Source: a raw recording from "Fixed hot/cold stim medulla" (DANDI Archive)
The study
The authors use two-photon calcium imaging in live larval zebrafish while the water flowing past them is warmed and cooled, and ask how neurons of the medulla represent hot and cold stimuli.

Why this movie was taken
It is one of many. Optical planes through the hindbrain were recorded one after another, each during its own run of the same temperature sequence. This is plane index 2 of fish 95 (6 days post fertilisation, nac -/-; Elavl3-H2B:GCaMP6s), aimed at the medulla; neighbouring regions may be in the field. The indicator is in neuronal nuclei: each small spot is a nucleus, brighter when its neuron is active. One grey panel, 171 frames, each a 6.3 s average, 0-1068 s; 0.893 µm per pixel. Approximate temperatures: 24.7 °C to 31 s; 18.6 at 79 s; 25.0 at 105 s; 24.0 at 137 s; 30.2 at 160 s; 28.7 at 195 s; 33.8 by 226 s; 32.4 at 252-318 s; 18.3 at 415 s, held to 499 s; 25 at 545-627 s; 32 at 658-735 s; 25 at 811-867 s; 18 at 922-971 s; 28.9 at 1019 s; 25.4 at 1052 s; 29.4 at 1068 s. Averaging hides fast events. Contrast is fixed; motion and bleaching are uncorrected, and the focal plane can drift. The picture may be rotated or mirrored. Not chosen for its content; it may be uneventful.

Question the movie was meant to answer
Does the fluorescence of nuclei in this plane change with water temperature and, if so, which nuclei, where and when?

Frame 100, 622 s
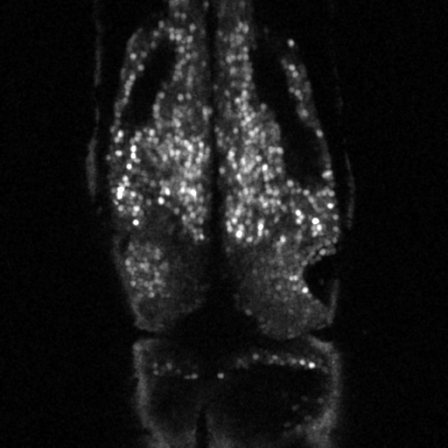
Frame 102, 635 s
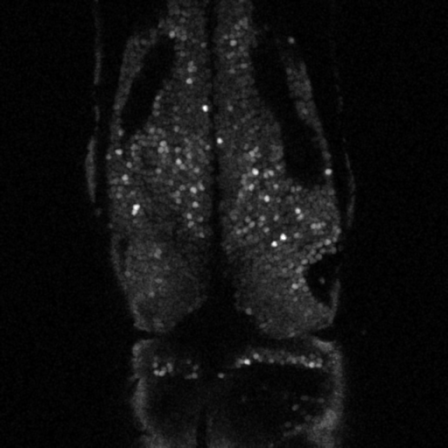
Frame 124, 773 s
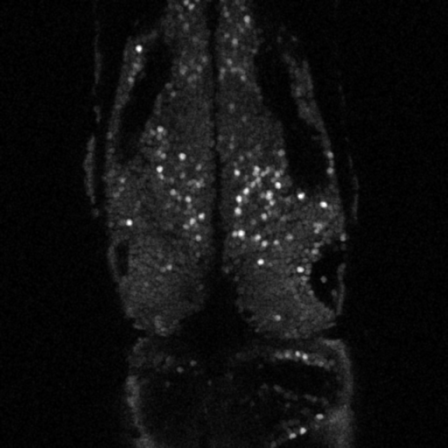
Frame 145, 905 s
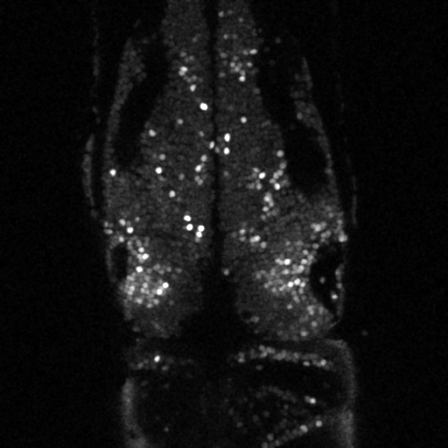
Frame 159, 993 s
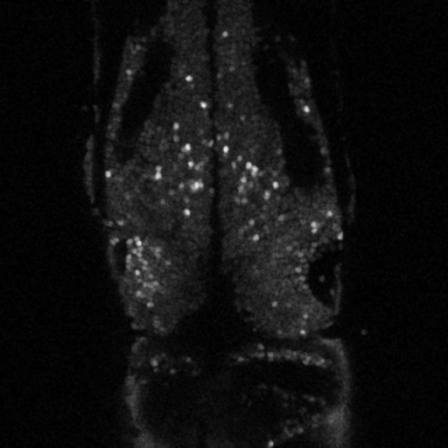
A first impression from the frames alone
Two bursts stop at the same sharp rostral border and spare the cold clusters. Seen: at 622 s and 999 s, dense recruitment ends along much the same oblique line on each side of the midline, and the rostral lateral clusters beyond it hardly change. The two events are 377 s apart and occur in different thermal contexts. Inference: an anatomical or functional compartment, perhaps a shared motor or arousal network bounded at a rhombomere or nuclear border, excludes the cold-sensing territory. Because the clusters stay out of a probable strong movement, their cold responses are unlikely to be mainly motor.

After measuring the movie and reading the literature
Hindbrain bursts stop at a sharp front border
In larval zebrafish, sudden brief bursts that light up most of the hindbrain stop at a sharp line, and almost everything in front of the line stays out, including most of a group of cold-responsive nuclei.

Twice in this recording most of the medulla and middle hindbrain lights up for about two 6 s frames and falls back. Both times the activity stops at a curved line on each side: the rise drops from 0.56 to 0.08 raw units within about 20 um in burst 1 and from 0.41 to 0.04 in burst 2, while resting brightness is continuous. The two lines differ by about one nucleus, slightly more than the measured image motion. Averaging could blur such an edge but not create it.

Cold-responsive clusters lie in front. At fixed positions, 6 of 43 front cold nuclei doubled in burst 1 and 2 of 43 in burst 2, against 29 and 11 of 46 behind. The contrast repeats in fish 95 plane 0 (4/51 against 19/51) and fish 85 (4/38 against 35/56); it is weaker in plane 5 (1/22 against 9/71) and in fish 73 (6/26 against 22/66), whose border is leaky.

Several results go against a stronger reading. Positions with no cold nuclei are spared in front and recruited behind just the same, so the bursts respect a territory and do not single out cold cells. My earlier claim that cold nuclei behind the line are special joiners failed this control and is withdrawn. A minority of front cold nuclei do join burst 1, and in burst 2 a small rise could hide under the decaying cold response. The focal plane moves with temperature; it matched some cold frames well at burst 2 but the coldest ones less well.

The bursts are also not two alike chance events. A burst at the very same frame 160 occurs in five of six runs, weakly and without a clear border in plane 14, and is missing in fish 73, which has one ten frames later. So burst 2 is probably evoked, by fast re-warming from 18 C or by something unlisted near 1000 s. The burst at 622 s is confined to this run.

What is seen is a sharp, repeatable border. What is untested is its identity (cerebellum by shape only), its cause and any movement: there is no tail record, and image smear precedes burst 2. That cold responses are not mainly motor is therefore not shown; staying out of one kind of event does not exclude other motor signals.

The nearest paper opened, PMC6134141, maps swimming-related hindbrain activity and finds cerebellar signals that differ, but excludes struggles and has no temperature; PMC4841782 also finds weaker cerebellar tuning. No paper on this dataset was found. What is left as new is modest: a near-global burst with a sharp front edge that leaves a cold-responsive territory mostly out. Atlas registration and tail tracking would decide it.

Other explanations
1. Clusters merely out of focus: about 7 %. For: plane shifts with temperature, and the coldest frames match less well (0.66-0.69). Against: frames 142 and 157 match at 0.92, nuclei are resolved beyond the border in both bursts, baseline continuous.
2. Motion, brightness or processing artefact: under 3 %. A 6.3 s average with light smoothing cannot make one side of a fixed line brighten threefold; nuclei decay over 2 frames; saturation negligible.
3. Weak joining that is masked: partly true. For: 6/43 doubled in burst 1 against 12/160 control positions, median 1.34; in burst 2 the fall of the cold response levels off (0.86, 0.57, 0.55), so a small rise could hide under decay.
4. Two different kinds of event sharing a border: about 40 %. For: frame 160 is shared, frame 100 unique, and overlap is moderate.
5. Neighbour light inflating caudal cold counts: likely contributes. Control positions between nuclei double just as often, and in plane 0 the caudal cold count falls from 30/51 with search to 19/51 without.
6. Fast warming or an unlisted stimulus as trigger of burst 2: cannot tell. Fish 73, warmed more slowly, lacks it.
7. The network ends at the border, or skips the territory: fish 73 shows activity further forward (6/34 nuclei, null 0/34), favouring skipping; other planes do not settle it (plane 5: 4/49, null 3/49).

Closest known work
Nearest opened: PMC6134141 (passages), hindbrain activity during visually driven swimming at cellular resolution. Same: larval zebrafish, locomotor hindbrain clusters spanning rhombomeres, cerebellar pixels behaving differently (suppressed by the moving stimulus). Differs: struggles and escapes excluded, no temperature, no sharp border in the passages read.
PMC4841782 (opened, passages): turn-related activity prominent in hindbrain, weaker and less tuned in cerebellum; fictive swims without struggles or startles, no temperature.
PMC10545542 (opened, passages): locomotor region recruits pontine to medullary reticulospinal cells; one cell class, no temperature.
PMC11255392 (opened, passages): dense granule-cell responses to light; no temperature, no bursts.
PMC12393609 (opened, passages): vigorous tail swings at imaging onset; motor and non-motor groups by region; different manipulation.
PMC5701187 (abstract opening only): granule-cell population in optokinetic behaviour.
Left as new: only the sharp shared border of a near-global burst lying in front of recruited medulla and behind a cold-responsive territory, in a thermal experiment.

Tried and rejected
My own first claim, that caudal cold nuclei are distinctive joiners, is withdrawn: at fixed positions they doubled in 29/46, 11/46, 19/51 and 35/56, against control caudal positions 369/596, 342/644, 371/607 and 366/672.
Also rejected: label or illumination edge; image shift and saturation; defocus as sole cause at burst 2; frame 100 as a protocol event; burst 2 as spontaneous; smear as proof of movement in burst 2; plane 14 as a replicate of the border.
Not possible: atlas registration, tail tracking, order of recruitment within 6.3 s.
Raw-data handling: display gamma was inverted before measurement. Averaging cannot make the border but can hide brief or weak joining and blur time order. Only the last 11 raw frames are missing, so excerpting is not a cause.

